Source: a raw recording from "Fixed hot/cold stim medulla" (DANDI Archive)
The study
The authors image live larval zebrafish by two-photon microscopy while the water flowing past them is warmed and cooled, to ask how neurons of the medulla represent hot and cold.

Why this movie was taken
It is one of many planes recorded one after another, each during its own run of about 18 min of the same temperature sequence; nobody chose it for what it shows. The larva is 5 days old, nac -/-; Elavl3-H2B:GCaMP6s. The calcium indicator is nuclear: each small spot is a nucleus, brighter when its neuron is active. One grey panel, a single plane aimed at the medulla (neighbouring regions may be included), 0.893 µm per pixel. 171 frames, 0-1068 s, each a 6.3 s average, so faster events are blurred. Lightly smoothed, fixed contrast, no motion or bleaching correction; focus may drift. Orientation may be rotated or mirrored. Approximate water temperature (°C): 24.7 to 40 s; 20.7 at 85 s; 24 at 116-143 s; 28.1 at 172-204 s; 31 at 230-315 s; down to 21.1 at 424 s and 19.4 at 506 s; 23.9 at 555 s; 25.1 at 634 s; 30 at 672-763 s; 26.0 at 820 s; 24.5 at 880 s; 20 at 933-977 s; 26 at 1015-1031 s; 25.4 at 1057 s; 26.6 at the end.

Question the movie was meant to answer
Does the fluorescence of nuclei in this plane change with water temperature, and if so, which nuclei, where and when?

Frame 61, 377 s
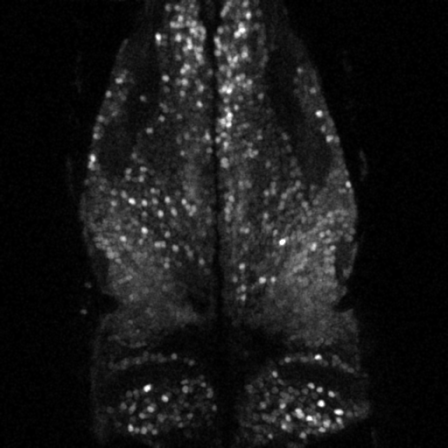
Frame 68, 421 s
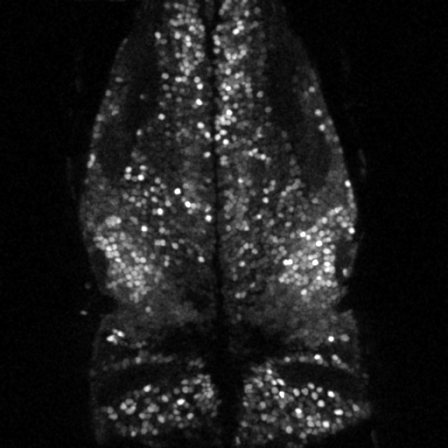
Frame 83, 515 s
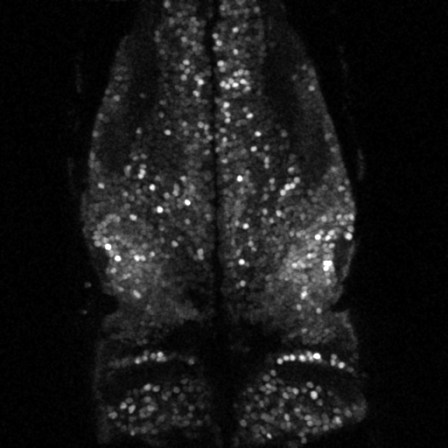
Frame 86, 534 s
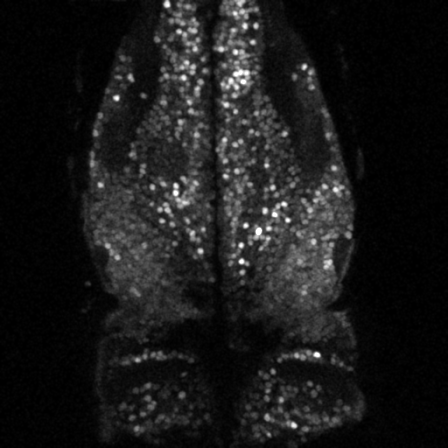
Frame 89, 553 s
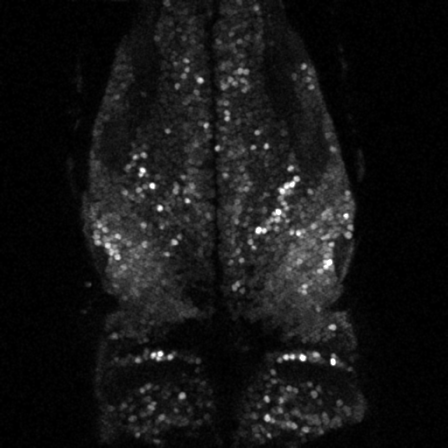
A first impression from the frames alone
Caudal medulla shows hysteresis: mostly quiet in heat, re-engaged at the start of cooling while still warm. Strong caudal bursts are rare through both hot plateaus. Caudal neurons then rise from 358 s and from 791 s, when the water is still near or above 26-28 °C, and stay raised rather than flashing. The 364 and 792 s patterns look alike. The same temperatures on the way up show little caudal activity. This is notable because heat is generally expected to promote swimming in larvae (established knowledge), so either caudal activity is not simple swim drive or falling temperature itself engages it. Bursts at constant temperature show that cooling is not necessary.

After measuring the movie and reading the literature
Hindbrain cells fire as warm water cools
In two of three larval zebrafish, many neurons at the rear of the hindbrain were mostly quiet while water warmed or stayed hot, and became active soon after it began to cool, while it was still about as warm as it had been on the way up.

Two limits come first. No movie passes the circular-shift test for more caudal activity on cooling than on warming (p=0.064-0.090 in five, 0.78 in fish 91), and no tail, flow or at-the-fish temperature record exists. The cause is untested.

What is seen is clear. Caudal medulla neurons of this larva are mostly quiet through both hot plateaus and both warming limbs. When hot water cools, nuclei on both sides of the midline brighten near 28 °C. The first reader's observation holds, with corrections: strong activity begins 18 s into the fast part of ramp 1 and 29 s into ramp 2, and a weak rise precedes ramp 2 while the water is still hot.

The response repeats by cell. Of 77 caudal nuclei, 54 were selected on cooling 1; about 52 of 54 rose again on cooling 2, and change maps correlate at r=0.89. At 25-28.5 °C their median is 0.25 on warming and 3.29 on held-out cooling. Brief bursts recruit about 91% of the cooling nuclei, but in other proportions (r=0.22-0.28). Each frame averages 6.3 s, so frequent swims could look sustained; a swimming change remains a live reading.

Temperature level alone does not fit: steady 24-25 °C is quieter than falling 27 °C, and activity decays after ramp 2 flattens. Rate alone does not fit either: cooling from about 24.5 °C gives nothing until about 22-23 °C. Cooling relative to an adapted warm state, plus a cold response, fits both; that is inference. A lagging thermometer leaves a difference here and in planes 2 and 6 at 30 s, removes it in plane 16, and cannot be tested fully in fish 76. Focus proxies covary with caudal signal (rho 0.40 and 0.76), but at equal likeness to plane 6 the signal is about double during cooling. Fish 76 responds within seconds of onset, so a flow cue is not excluded.

The effect repeats in 4 of 5 other movies, but in 2 of 3 fish. Plane 16 is weak. Fish 91 nuclei chosen the same way prefer neutral or warming water.

So the interpretation is partly supported: direction matters in these five movies; 'not simple swim drive' is not shown. The nearest opened paper reports slow-cooling neurons enriched in forebrain, cold-excited neurons in hind- and midbrain, and mixed temperature-behaviour neurons. What is left is a caudal-medulla case measured against warming at equal temperature. The dataset record states no results, and two close papers could not be opened. A dip at 24.0-25.0 °C in 4 of 5 positive movies is worth a repeated-ramp test with tail recording.

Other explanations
1. More frequent or changed swimming triggered by cooling (35%, compatible with the description; untested). For: about 91% of cooling nuclei take part in a burst, and 6.3 s averaging of a slow nuclear indicator can merge many swim bouts into an apparently sustained signal. Against: cooling and burst change maps differ (r=0.22-0.28). No behaviour recorded.

2. Response to temperature level, with thermometer lag (25%). For: a shift raises the level-only fit in 5 movies; at 30 s plane 16 loses its difference (0.5 v 0.6); fish 76 cannot be tested beyond 10 s (1.6 v 2.8). Against: at 30 s main is still 0.3 v 2.2, plane 6 0.8 v 2.3, plane 2 0.3 v 1.7; best level-only R2 in main 0.54. Temperatures here are interpolated from the caption.

3. Focus change with temperature (15%). For: likeness to plane 6 rises 0.25 to 0.45 during cooling 1; caudal signal correlates with the plane 6-5 likeness difference (rho 0.40), bright area (0.76) and a landmark ratio (-0.34). Against: at equal likeness (0.33-0.35) caudal signal is 151-177 at 358-371 s, 78-85 at 867-880 s; neighbouring planes behave alike. These proxies are themselves altered by activity, so drift is not excluded.

4. Flow or valve change at ramp onset (10%). For: no flow record; fish 76 responds within seconds (1.4 at 320 s after onset at 318 s). Against: main onset 18-43 s late; cooling from about 24.5 °C gives no prompt response.

5. Indicator brightness or bleaching (<5%). Against: several-fold changes in single nuclei, other groups falling, reversible.

6. Chance bursts (10%). For: shift p above 0.05. Against: the same nuclei repeat across two ramps in 4 of 6 movies at r 0.87-0.90.

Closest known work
Nearest opened: PMC10310322 (Costabile 2023). Same: larval zebrafish, thermal stimuli, slow nuclear indicator; a cluster most responsive to cooling over slow timescales (enriched in forebrain), a cluster excited by cold (mainly hind- and midbrain), a rate-of-heating cluster almost only in hindbrain, and mixed temperature-behaviour neurons. Left as new: in the passages read, no caudal medulla neurons engaged on cooling from hot, and no comparison of falling with rising water at equal temperature.

PMC12151342 (opened): swim generation depends on the temperature derivative; behaviour and model predictions, no new imaging.

PMC8456632 (opened): steady 18-33 °C, inter-bout interval lengthens from 1 to 1.4 s from 26 to 18 °C, cold avoidance needs direct gradient sensing; no neural recording in the passages read.

PMC5985529 (Haesemeyer 2018) and PMC11089014 (Palieri 2024) could not be opened; both may be closer, so novelty is uncertain.

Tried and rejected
Region means were weak or absent in planes 2 and 6; nucleus-level traces show the effect there, so the repeat depends on choosing nuclei on cooling 1 and testing on cooling 2. A fixed delay after every cooling onset fits main-movie onsets at 69, 358, 792 and 898-905 s, but fish 76 starts within seconds; thresholds (28 °C from hot, 22-23 °C from neutral) fit as well. Level tuning with lag was fitted. Fish 91, same pipeline: 24 of 54 nuclei selected; they rise early in ramp 2 (about 0 to 1.9 by 760 s) but are higher at steady 24-25 °C (4.10) and on warming (2.64) than on held-out cooling (0.79), so not cooling-selective. Averaging check: 6.3 s frames cannot separate steady firing from frequent short events, so 'stays raised rather than flashing' is unproven. Projection: single planes, no projection. All frames were used. Display gamma was inverted before measuring; little clipping.

